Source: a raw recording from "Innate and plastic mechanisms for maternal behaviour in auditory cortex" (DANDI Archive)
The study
The authors image calcium in excitatory or inhibitory neurons of the auditory cortex of female mice while playing pure tones, recorded pup distress calls or calls morphed in tempo. Virgin females can learn to retrieve isolated pups while co-housed with a mother and litter; the study asks how much cortical sensitivity to pup calls is innate and how experience and oxytocin shape it.

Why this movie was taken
It is one of many recordings made at baseline and at stages of co-housing, to compare sound responses. This C57BL/6 virgin, tested for retrieval every 12 h, had just begun to retrieve pups. Pure tones in half-octave steps were played; sound times are not stored. Two-photon imaging in vivo, one grey panel: a calcium indicator (type not recorded) in inhibitory neurons, brighter as calcium rises with firing. Excerpt of raw frames 1209-1442 of 1450, 3.9 frames per second, 0 to 58.62 s. Running mean of 5 frames (1.3 s) and slight smoothing blur fast events; fine flickering grain is photon noise. Contrast is fixed; motion and bleaching are not corrected. Scale not recorded; the picture may be rotated or mirrored. The clip was not chosen for its content and may be uneventful.

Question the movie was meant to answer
Do inhibitory neurons change in brightness during a period of tone playback, and if so which ones, when and for how long?

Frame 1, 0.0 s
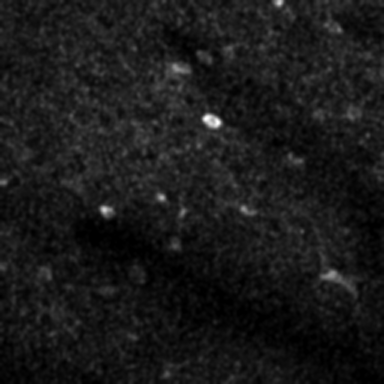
Inhibitory neurons, a sparse minority of auditory cortex cells, release GABA and set how strongly, how long and how selectively the surrounding excitatory cells answer sound. When they fire, calcium enters through voltage-gated channels and their indicator brightens, then fades over a second or so as calcium is cleared. In other work, many interneurons, notably parvalbumin cells, are driven by tones, often with broader tuning than excitatory cells, and inhibition is remodelled as females gain experience with pups. This recording asks which of these cells respond to pure tones in a female that has just begun retrieving.

Here about a dozen or more labelled cells stand apart in a dim mesh of dendrites and axons. One oval soma outshines the rest, its rim brighter than its centre, as expected when indicator fills the cytoplasm and spares the nucleus. A few smaller somata are moderately bright, many are barely above the neuropil, and one elongated cell shows tapering processes. Small dark holes are probably unlabelled cell bodies, and the broad dark bands are probably shadows of overlying vessels.

One frame cannot separate firing from high expression: the brightest cell may be active, indicator-rich or unhealthy. Only changes from this level will tell.

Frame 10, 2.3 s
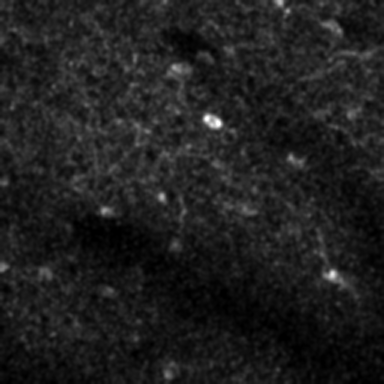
The inhibitory neuropil brightens as a whole, most simply because calcium rises in many dendrites and axons at once, as a tone or a jump in arousal would cause. From about 1.5 s fine neurites stand out beside the oval cell and across the cortex, and by 2.3 s the neuropil is nearly a third brighter than at the start. About a tenth of the tissue clearly gains while almost none loses. A shift of focus would trade some structures for others, and cells hardly move sideways here, so calcium is favoured.

The cell bodies behave more individually. The elongated cell's soma and ascending process brighten together, while the brightest soma changes little. The soma beside the large dark band fades, perhaps clearing calcium from earlier firing. The elongated cell's other limb weakens and a faint ring-shaped cell below the band is lost, so a small change of depth may add to the picture.

A tone response should be brief and should return with later tones; a depth change need not follow any timetable.

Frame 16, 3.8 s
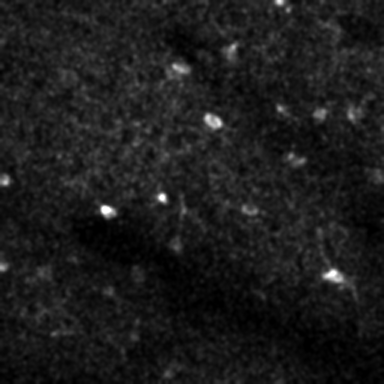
The shared rise in inhibitory dendrites and axons ends within about a second, while a selected set of cell bodies brightens behind it. The neuropil peaks near 2.8 s and is largely back down by 3.8 s. Meanwhile a row of three somata on the far side of the oval cell, one near the upper dark band, one at the tissue edge, the compact soma, the soma beside the large dark band and the elongated cell all gain. Calcium arriving first in thin neurites and then building up in the somata of the cells that fire most would produce this order. Thin processes also clear calcium faster than somata, because they have more membrane for their volume.

The vanishing of neurites does not by itself show that they left focus, since a quiet neurite barely stands out from the mesh. Cells hardly shift sideways.

Some mixed changes remain: the curved cell near the tissue margin and the lowest soma dim, and the faint ring-shaped cell returns, so a small depth change may contribute. The oval cell changes little. If the brighter somata were firing, they should fade over the next seconds in place.

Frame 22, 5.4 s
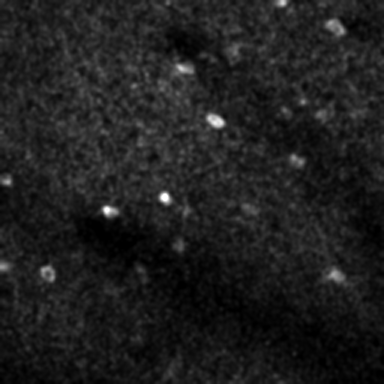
The brain now shifts, so changes in which inhibitory neurons are in view mix with changes in their calcium. From about 4 s most cells slide in one direction, by roughly a fifth of a soma's width at 5.4 s. The oval soma loses its dark centre, as expected if the optical section leaves its nucleus. From about 4.4 s the curved soma near the tissue margin returns, and a soma below the large dark band sharpens into a ring, cytoplasm around a dark nucleus, by 5.1 s. Both could be entering focus, though they could also be firing.

The row of three somata fades over the same second, and the elongated cell dims until its processes are barely visible. These cells were among those that brightened at 3.8 s, so clearance of calcium would fit as well as a new depth. The soma beside the large dark band also starts to fade, whereas the compact soma keeps rising to about 5 s and holds, so the cells do not share one time course.

If the ring-shaped and curved cells fade with sharp outlines while others hold steady, calcium becomes more likely for them.

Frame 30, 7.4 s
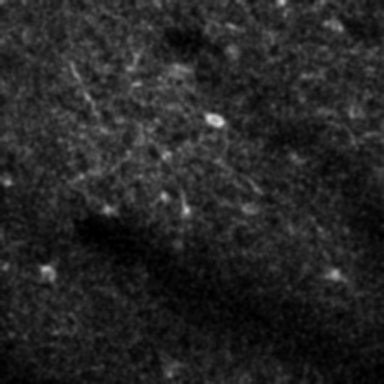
A second, stronger shared rise in the inhibitory neuropil begins near 7 s, on top of a real displacement of the brain. From about 6 s the compact soma and the soma beside the large dark band dim steadily, as cells clearing calcium would, though a new depth could do the same. The sideways shift is largest near 6.7 s, then starts to reverse. From about 7 s, long, thin neurites emerge and strengthen quickly to 7.4 s, when the neuropil is already some 40% above its recent floor. A small triangular soma with an ascending process, beside the compact cell, brightens with them.

This repeats the event near 2.8 s, about five seconds earlier: dendrites and axons rise throughout the tissue, far more structures gain than lose, and the rise takes less than a second. A tone drive would explain it. A startle-like movement could accompany the sound, and with the brain still displaced a focus contribution cannot be excluded.

The ring-shaped cell opens into a horseshoe and dims while the oval soma regains its dark nucleus, so refocusing explains at least those changes. The curved cell's fade is undecided.

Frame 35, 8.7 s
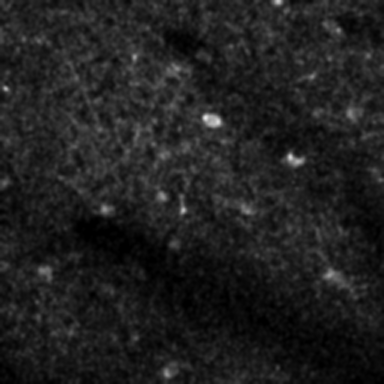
The second neuropil event peaks near 7.9 s and is mostly over by 8.7 s, so inhibitory dendrites and axons are driven briefly and together, about 5.1 s after the first peak. The neuropil reaches roughly 50% above its recent floor, the strongest so far. The triangular soma beside the compact cell peaks with it, about three times its resting level, and falls again in the same outline, which makes it a good candidate for a tone-evoked response. Similar timing and brevity at both peaks favour a repeated stimulus over a chance drift in depth.

A second inhibitory neuron answers later. The crescent cell on the far side of the oval soma is near the neuropil level at 7.4 s, brightens from about 8.2 s and by 8.7 s is second only to the oval soma. Firing could do this, and the running mean would stretch a sudden onset into such a ramp.

The brain also slides back to its earlier position between 7.4 and 8.7 s, so movement, perhaps triggered by the sound, remains a serious alternative for single cells. A decay with the crescent's outline intact would favour calcium.

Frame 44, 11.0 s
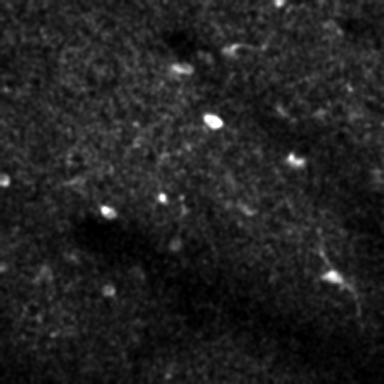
A group of inhibitory neurons fires up almost together from about 10 s, probably through a shared network or arousal-related input. Little changes until about 9.7 s. By 10.8 s the oval soma, the soma beside the large dark band, the compact soma, the elongated cell with both its processes, a soma at the tissue edge and one below the band all shine. A flat soma near the upper dark band and one with a fine curved process join them. The neuropil rises too, by about a fifth between 9.5 and 11 s, as expected when many labelled cells and their branches become active.

This rise comes about three seconds after the neuropil peak of 7.9 s, so it does not keep the spacing of the first two peaks and need not be sound-driven. The brain has nearly settled, so movement is a weaker explanation than before, though the lowest soma and the ring-shaped cell fade.

The oval soma gains sharply within its outline; clipping at its peak hides its nucleus. The crescent cell has stayed bright for over two seconds in the same two-lobed form, more like sustained firing than one brief response.

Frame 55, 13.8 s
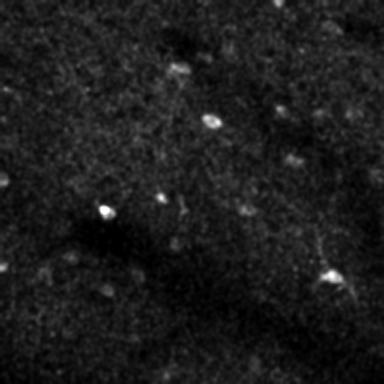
The shared burst subsides, and a third brief neuropil event follows it. The oval inhibitory neuron peaks near 11.5 s and fades by more than a third by 13.8 s within a steady outline; its nucleus reappears because the soma is no longer clipped to white. The crescent, flat and short-process cells fade over the same seconds, the crescent keeping its two-lobed form. A common decay in place is what clearing calcium after firing should give.

The neuropil dips near 12 s, then rises again to peak at about 13.1 s and is back down by 13.8 s. This comes about 5.1 s after the peak at 7.9 s, as that one followed the peak near 2.8 s. Three brief, tissue-wide rises at one spacing suggest that each follows a tone, although sound times are not stored. Cells shift by only a few hundredths of a soma's width per frame.

Two cells respond again. The elongated cell dims until about 12.3 s, then nearly doubles by 13.8 s with its ascending process, and the soma beside the large dark band dips and recovers. Their second rises begin with the neuropil event, so they may include a tone response.

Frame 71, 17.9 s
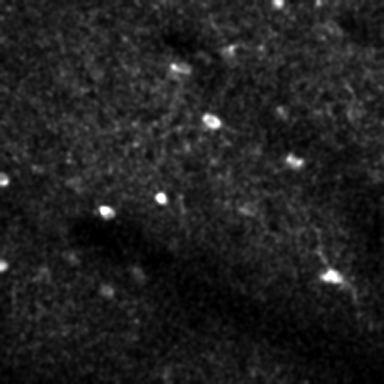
A large co-activation of inhibitory neurons begins after a quiet spell. Until about 16 s calcium mostly runs down: the oval soma continues its slow fade with its outline held, the elongated cell dims, a small soma beyond the oval one nearly disappears, and the neuropil stays low. The soma beside the large dark band and the two-lobed crescent cell start to strengthen from about 16.6 s. Between 17.2 and 17.9 s the oval, elongated, compact, flat and tissue-edge somata all gain sharply without moving, and fine neurites sharpen near the oval soma.

This shared rise comes close to the fourth expected beat, near 18 s, of a rhythm of about 5.1 s seen in the neuropil peaks at 2.8, 7.9 and 13.1 s. A tone may therefore have triggered it. However, some somata begin to climb a second earlier, and more cells join than in the earlier neuropil events, so arousal or ongoing network activity probably adds to any sound drive.

Very few structures lose signal, which argues against a change of focus. The duration will help: a tone response alone should fade within a second or two.

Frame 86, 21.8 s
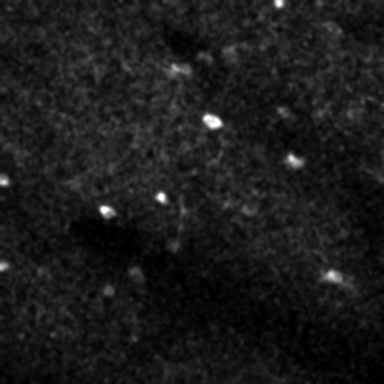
The group of inhibitory neurons rises further and then fades together, the decay expected when calcium is cleared after a bout of firing. The elongated cell peaks near 18.4 s, the compact and crescent cells near 19 s, and the oval, flat and short-process cells near 19.3 s. Most are falling by 20.5 s in the same places. The compact cell shrinks to a bright core as its brightness drops, the oval cell's nucleus reappears as it leaves saturation, and the flat cell's outline grows patchy as it sinks toward the neuropil. None of these needs a change of depth, and cells hardly shift.

The neuropil peaks near 18.7 s and stays raised for over two seconds, longer than the brief peaks at 7.9 and 13.1 s. A tone near 18 s could have started the event, but its length and the number of somata suggest that arousal or network activity prolonged it.

Recovery is not uniform. The crescent dims to about 21 s and rises again by 22 s, as does an edge soma, while the soma beside the large dark band declines more slowly. These cells therefore share an input without being locked together.

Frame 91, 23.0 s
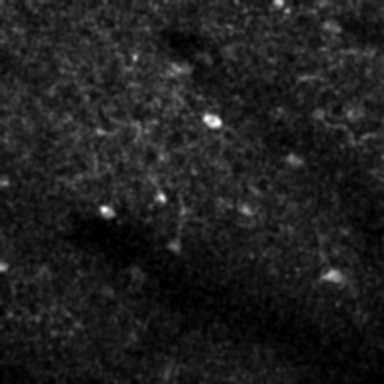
The inhibitory neuropil brightens again from about 22.5 s while most cell bodies are still winding down from the bout near 19 s. Dendrites or axons emerge across the cortex, including a long, kinked process beyond the crescent cell, and by 23.0 s the neuropil is a fifth brighter than at 21.8 s. About six times as much tissue gains as loses, and the losses are almost all in somata that were already fading. Cells do not shift. This is a shared calcium rise in fine processes overlapping a decline in cell bodies, more than a trade between depths.

Its timing fits a tone. It falls close to the next beat of the rhythm of about 5.1 s set by the peaks at 2.8, 7.9 and 13.1 s and joined by the event near 18 s. Arousal alone would not be expected to recur so regularly.

The crescent fades sharply over this half second and the oval and compact cells dim, so strong firing in these somata is not part of the response. A faint soma at the edge of the large dark band instead brightens with the neuropil, along with the neurite leading toward it.

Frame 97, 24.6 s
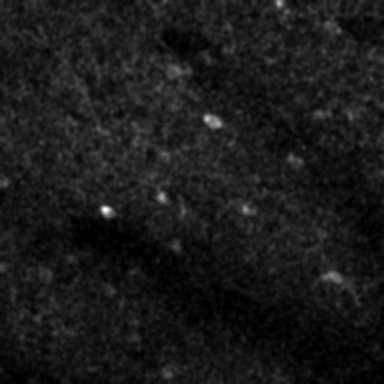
The brief neuropil event ends, and with it many inhibitory neurons return toward rest. The neuropil peaks near 23.6 s, over a third above its recent floor, and is back down by 24.6 s, a fall of about a second that suits clearance of calcium from thin dendrites and axons. The kinked process beyond the crescent cell and the other fine neurites fade with it; a thin process that has lost its calcium barely stands out from the mesh. A long, straight process remains visible by 23.8 s, perhaps a branch with slower kinetics or a small change of depth.

Cell bodies complete the decline that began after 19 s. The oval cell falls to about half its level of 21.8 s within its outline, and the compact, elongated and crescent cells drop too. The oval cell's slow fall probably reflects firing that tapered off over several seconds, since clearance after one brief response would be quicker.

The soma beside the large dark band stays bright and is now the brightest, so neither a general loss of light nor a shared withdrawal of inhibition explains the dimming.

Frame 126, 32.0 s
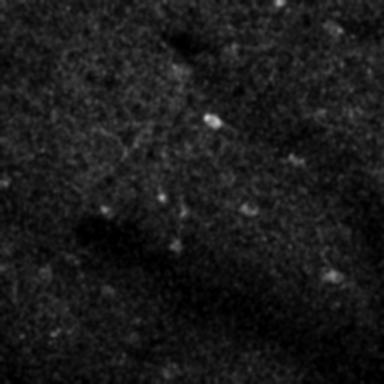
Inhibitory cell bodies are at their quietest, yet the neuropil gives one more brief pulse at the expected time. Near 28.4 s fine neurites crowd the cortex and the neuropil rises by about a quarter, then falls by 29.4 s. The pulse comes about 5 s after the one at 23.6 s and continues the earlier spacing, so a tone is the likeliest cause. No bright soma flares with it. The evoked calcium therefore lies mainly in dendrites and axons, either because few of these somata fire strongly to that tone or because the axons come from cells outside the plane. Cells do not shift, and many more structures gain than lose.

The soma beside the large dark band falls from about 25.5 s to roughly half by 28.2 s in its place, the tail end of activity that began before 20 s. Calcium clearance as firing stops explains this without a new depth.

The oval cell reaches its lowest level near 29.7 s and recovers a little within the same outline. Faint branching processes appear by 32.0 s and the crescent regains a weak curved rim, too little to call a response.

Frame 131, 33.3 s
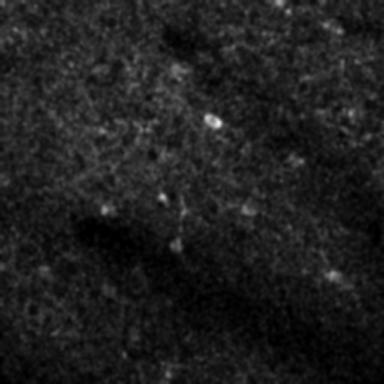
The inhibitory neuropil brightens again from about 32.5 s, on the same beat of about 5.1 s that has recurred since the start, most likely because another tone drives many dendrites and axons together. By 33.3 s it is about a quarter brighter than at 32.0 s. Almost a tenth of the tissue gains and almost nothing loses, and the cells do not shift. Short, beaded strands appear beside and beyond the oval cell. The dark holes, probably unlabelled cell bodies, stand out more because the mesh around them brightens while they do not, which a calcium rise in the neurites readily produces.

The bright cell bodies take little part. The oval and compact cells barely change, the crescent weakens slightly, and the elongated cell shows its ascending process more clearly with little gain in its soma. One of the small somata in the row beyond the oval cell begins to brighten. The signal therefore reports mainly synaptic drive or axonal firing in the network, with few somata recruited here.

The thin neurite beside the compact cell again reaches toward the faint soma at the large dark band.

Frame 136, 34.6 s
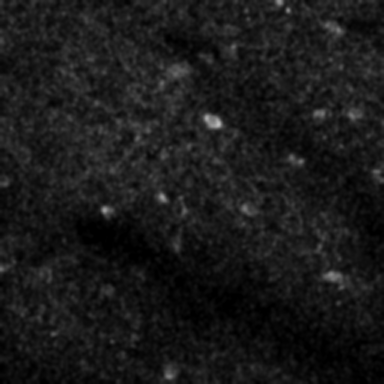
The neuropil pulse decays within a second, and a few inhibitory cell bodies brighten just behind it. The neuropil peaks near 33.5 s and is back down by 34.6 s, so the beaded strands sink into the mesh and the dark holes lose contrast as the brightness around them falls. Calcium leaving thin neurites explains both changes, with no sideways shift of the tissue.

Two compact somata in the row beyond the oval cell rise from about 33.5 s and peak near 34.0 and 34.6 s, and the lowest soma grows into a fuller body. The same two row cells brightened at 3.8 s, also just after a neuropil pulse. Recruitment of the same cells with the same delay makes a sound-evoked response plausible, perhaps to tones these cells prefer, although sound times are not stored.

Most other cells stay quiet. The oval cell holds near its resting level, the elongated cell loses its ascending process without its soma flaring, and the faint soma at the large dark band weakens. A small change of depth could add to these last changes.

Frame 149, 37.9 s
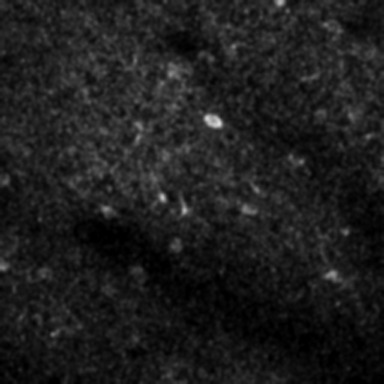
A new pulse starts in the inhibitory neuropil at about 37.5 s, again close to five seconds after the last, and by 37.9 s fine strands, the oval cell and a small triangular soma beside the compact cell are brightening together. That triangular cell, whose processes form the thin neurite seen earlier, rises in place with its ascending process; it did the same near 7.7 s. A tone is the likeliest drive, since the beat has been kept, the cells do not shift, and far more structures gain than lose. The oval cell gains while keeping its outline and dark nucleus, as firing would produce. The soma beside the large dark band and the compact somata beyond the oval cell do not join, so the response is selective.

Before that, activity drifts slowly. The lowest soma and the row cells fade after their brief rise, the crescent gains modestly to about 36.4 s, and an edge soma roughly doubles by 36.5 s before fading. A rounded soma below the large dark band emerges by 36.3 s. These slow, unsynchronised changes are probably ongoing activity in individual cells, with small changes of depth possible.

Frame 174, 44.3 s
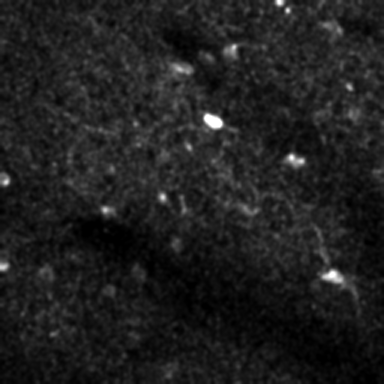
Inhibitory neurons show two kinds of activity: a brief pulse locked to the five-second beat, then a slow build-up in selected cells. The neuropil peaks near 38.7 s, about 40% above its floor, and is down by 39.7 s. The triangular soma peaks with it at about three times rest, repeating its behaviour at 7.7 s, so it is a strong candidate for a tone response. A soma at the tissue edge climbs about sixfold from 37.9 to 39.4 s and then declines slowly, and the flat and short-process cells rise to 39.4 s. These late-peaking somata suggest firing that outlasts the neuropil pulse.

From about 41 s the oval cell brightens within its outline and clips to white by 43.3 s, with a fine process emerging from its end. The crescent gains from about 42.2 s. The elongated cell follows by 44.3 s, its soma and both processes brightening together, as calcium spreading through a firing cell would look. The neuropil also rises, but gradually, with no sharp pulse on the expected beat near 43.7 s. Staggered onsets and a long plateau suggest arousal or network drive more than one tone.

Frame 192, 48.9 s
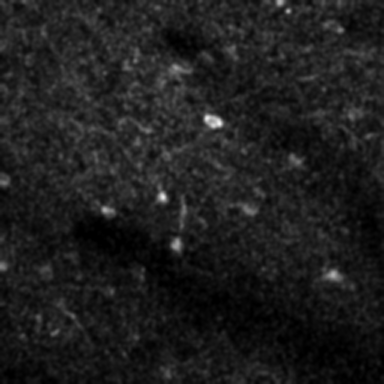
Sustained firing in a group of inhibitory neurons winds down while a new brief pulse crosses the neuropil. The oval cell stays clipped to white until about 46.6 s, then falls within its outline as its nucleus reappears, so it probably kept firing for some seconds. The crescent, flat and short-process cells also decline, mostly from about 47 s. Their shared fall in place fits calcium clearance after common activity. The elongated cell loses its ascending process by 46.6 s, before its soma fades, as expected because thin processes clear calcium faster than cell bodies.

The compact cell does the opposite, rising by more than half from 46.8 to about 48 s before fading, so inhibition is not switched off as a whole.

From about 48.2 s fine neurites brighten throughout the cortex, reaching about a fifth above the floor by 48.9 s, on the five-second beat. The faint soma at the large dark band doubles with them, from a low level held until 47.9 s, and the neurite leading to it brightens. No sideways shift occurs, so a tone-evoked response is the likeliest reading for this cell.

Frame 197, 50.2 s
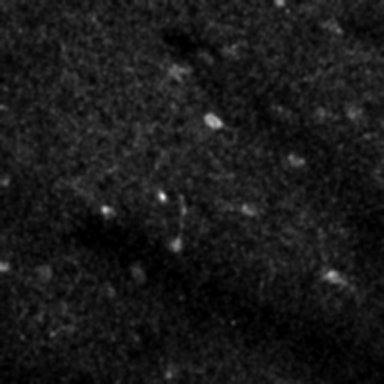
The pulse in inhibitory dendrites and axons ends within a second, as earlier ones did, while some cell bodies clear their calcium more slowly. The neuropil falls from about 49.1 s and reaches its floor by 50.2 s, taking the winding neurites and a long, straight process in the lower cortex with it. The faint soma at the large dark band peaks near 49.2 s and is still well above rest at 50.2 s, in the same outline. A slower decline in a soma than in thin processes is what calcium clearance predicts.

The compact cell loses the process above it but keeps a small bright core. The elongated cell's descending limb shows faintly, and rounded somata below the large dark band gain slightly.

The oval cell keeps dimming toward its resting level. Its rim and nucleus are hard to tell apart at 50.2 s, which could reflect low signal or a small change of depth; its outline and position do not change. The thin neurite still runs toward the soma at the large dark band, although a link between the two is not established, because the triangular soma along that neurite has flared without it.

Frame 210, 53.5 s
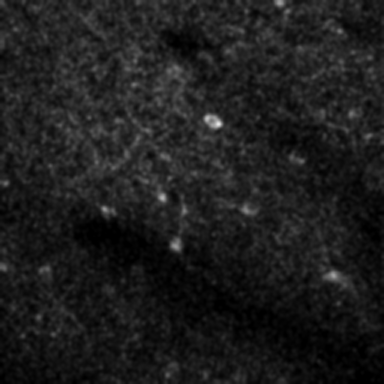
After a quiet interval the inhibitory neuropil brightens again on the five-second beat, most likely with the next tone. Until about 53 s it stays near its floor, although a diagonal process is faintly visible by 51.7 s, clearer by 52.5 s and part of a fork by 53.5 s. Between 53.0 and 53.5 s the surrounding dendrites and axons rise by about 15%, with no shift of the cells and very little tissue losing signal.

The faint soma at the large dark band, which was still fading from its response near 49 s, turns up again in the same half second and gains about half. Responding at two successive beats makes it one of the clearest candidates for a sound-driven cell, though another tone frequency or a movement triggered by sound could be involved.

Other somata are relaxing. The compact cell and the soma on the near edge of the large dark band dim from about 51 s, and the rounded somata below that band fade. The oval cell's rim and dark nucleus are clear again by about 50.7 s within the same outline, and it then holds roughly steady, so it takes no visible part in the pulse.

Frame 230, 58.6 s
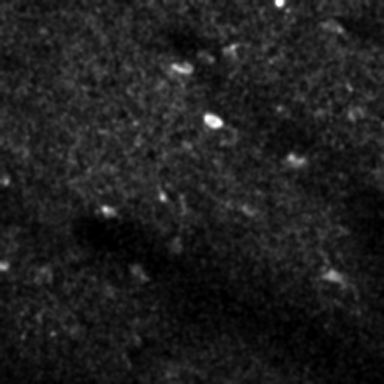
One more brief pulse of inhibitory neuropil activity ends, and then the oval cell's group begins another slow activation. The neuropil peaks near 54.0 s, about 30% above its floor, and is down by 55.0 s, taking the forked processes with it. The faint soma at the large dark band peaks with it and falls to rest by about 55.6 s. This keeps the five-second beat, so a tone remains the likeliest cause.

The crescent gains by 55.8 s and the oval cell from about 56 s within its outline. The flat and short-process cells join from about 57 s. The flat cell turns from a diffuse patch into a sharp curved rim, as an inactive cell near neuropil brightness would when its calcium rises; it showed the same outline near 19 and 45 s. A smaller neuropil rise accompanies them near 57.6 s, off the beat. This group also brightened near 19 s and 44 s, so a recurring network or arousal-related drive is likely.

The neuropil is rising once more at 58.6 s, close to the next beat, but the clip ends before its course, or any decay of the somata, can be seen.

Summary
Inhibitory neurons release GABA to control how strongly and how long auditory cortex answers sound; firing brings in calcium, which brightens their indicator. Here their dendrites and axons brighten together in brief pulses with a steady spacing of about 5.1 s, peaking near 2.8, 7.9, 13.1, 18.7, 23.6, 28.4, 33.5, 38.7, 48.9 and 54.0 s. Most pulses last little more than the 1.3 s averaging window and raise the neuropil by about 20 to 50%. Most add signal and take almost none away, and apart from 4 to 9 s the cells barely shift, so calcium explains them better than movement through the focal plane.

A slower pattern lies on top. The oval, crescent, flat and short-process cells, often with the elongated and compact cells, brighten for seconds in place near 11, 19 and 44 to 47 s. Part of the group rises again from 56 s.

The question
Yes: inhibitory neurons change in brightness, and the regular pulses are most likely tone responses. Sound times are missing, so this is inferred from the rhythm. Three other tone-playback excerpts, one from the same mouse, have neuropil pulses with a similar spacing of 5.0 to 5.2 s; a pup-call excerpt from this mouse does not. The neuropil responds on nearly every beat; only the beat near 43.7 s lacks a separate pulse. A few somata join selectively: a triangular soma near 7.7 and 38.7 s, the faint soma at the large dark band near 49 and 54 s, and two row cells after the pulses at 2.8 and 33.5 s. These responses last about one to three seconds. The oval cell's rises last longer, with a plateau from about 43 to 46.6 s, and often miss the beat, so they probably reflect another drive; clipping hides their peaks. The brain does shift between 4 and 9 s, with the ring-shaped cell changing form, so single-cell changes there are uncertain. Small changes of depth cannot be excluded elsewhere.

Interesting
1. The pulses could be driven by sound directly or by movements that sound triggers. In other mice, pure tones elicit whisker movements like those of spontaneous twitches, and some auditory cortex neurons follow the spontaneous ones (PMC13326863). Confidence that the pulses are stimulus-locked is fairly high; confidence in the direct route is moderate. The sound log, a face camera and a calcium-independent reference fluorophore would separate these.

2. Different somata answer different beats, while the neuropil answers nearly all. Different frequencies could recruit different cells, and the neuropil would pool many cells, including axons from outside the plane. Confidence is low to moderate with so few repeats. Sorting responses by tone frequency would test it.

3. The slow co-activation of the oval cell's group, partly off the beat, suggests a shared arousal or network input. Confidence is moderate that it is calcium, low for its cause. Pupil tracking, unclipped data and subtype markers would help.

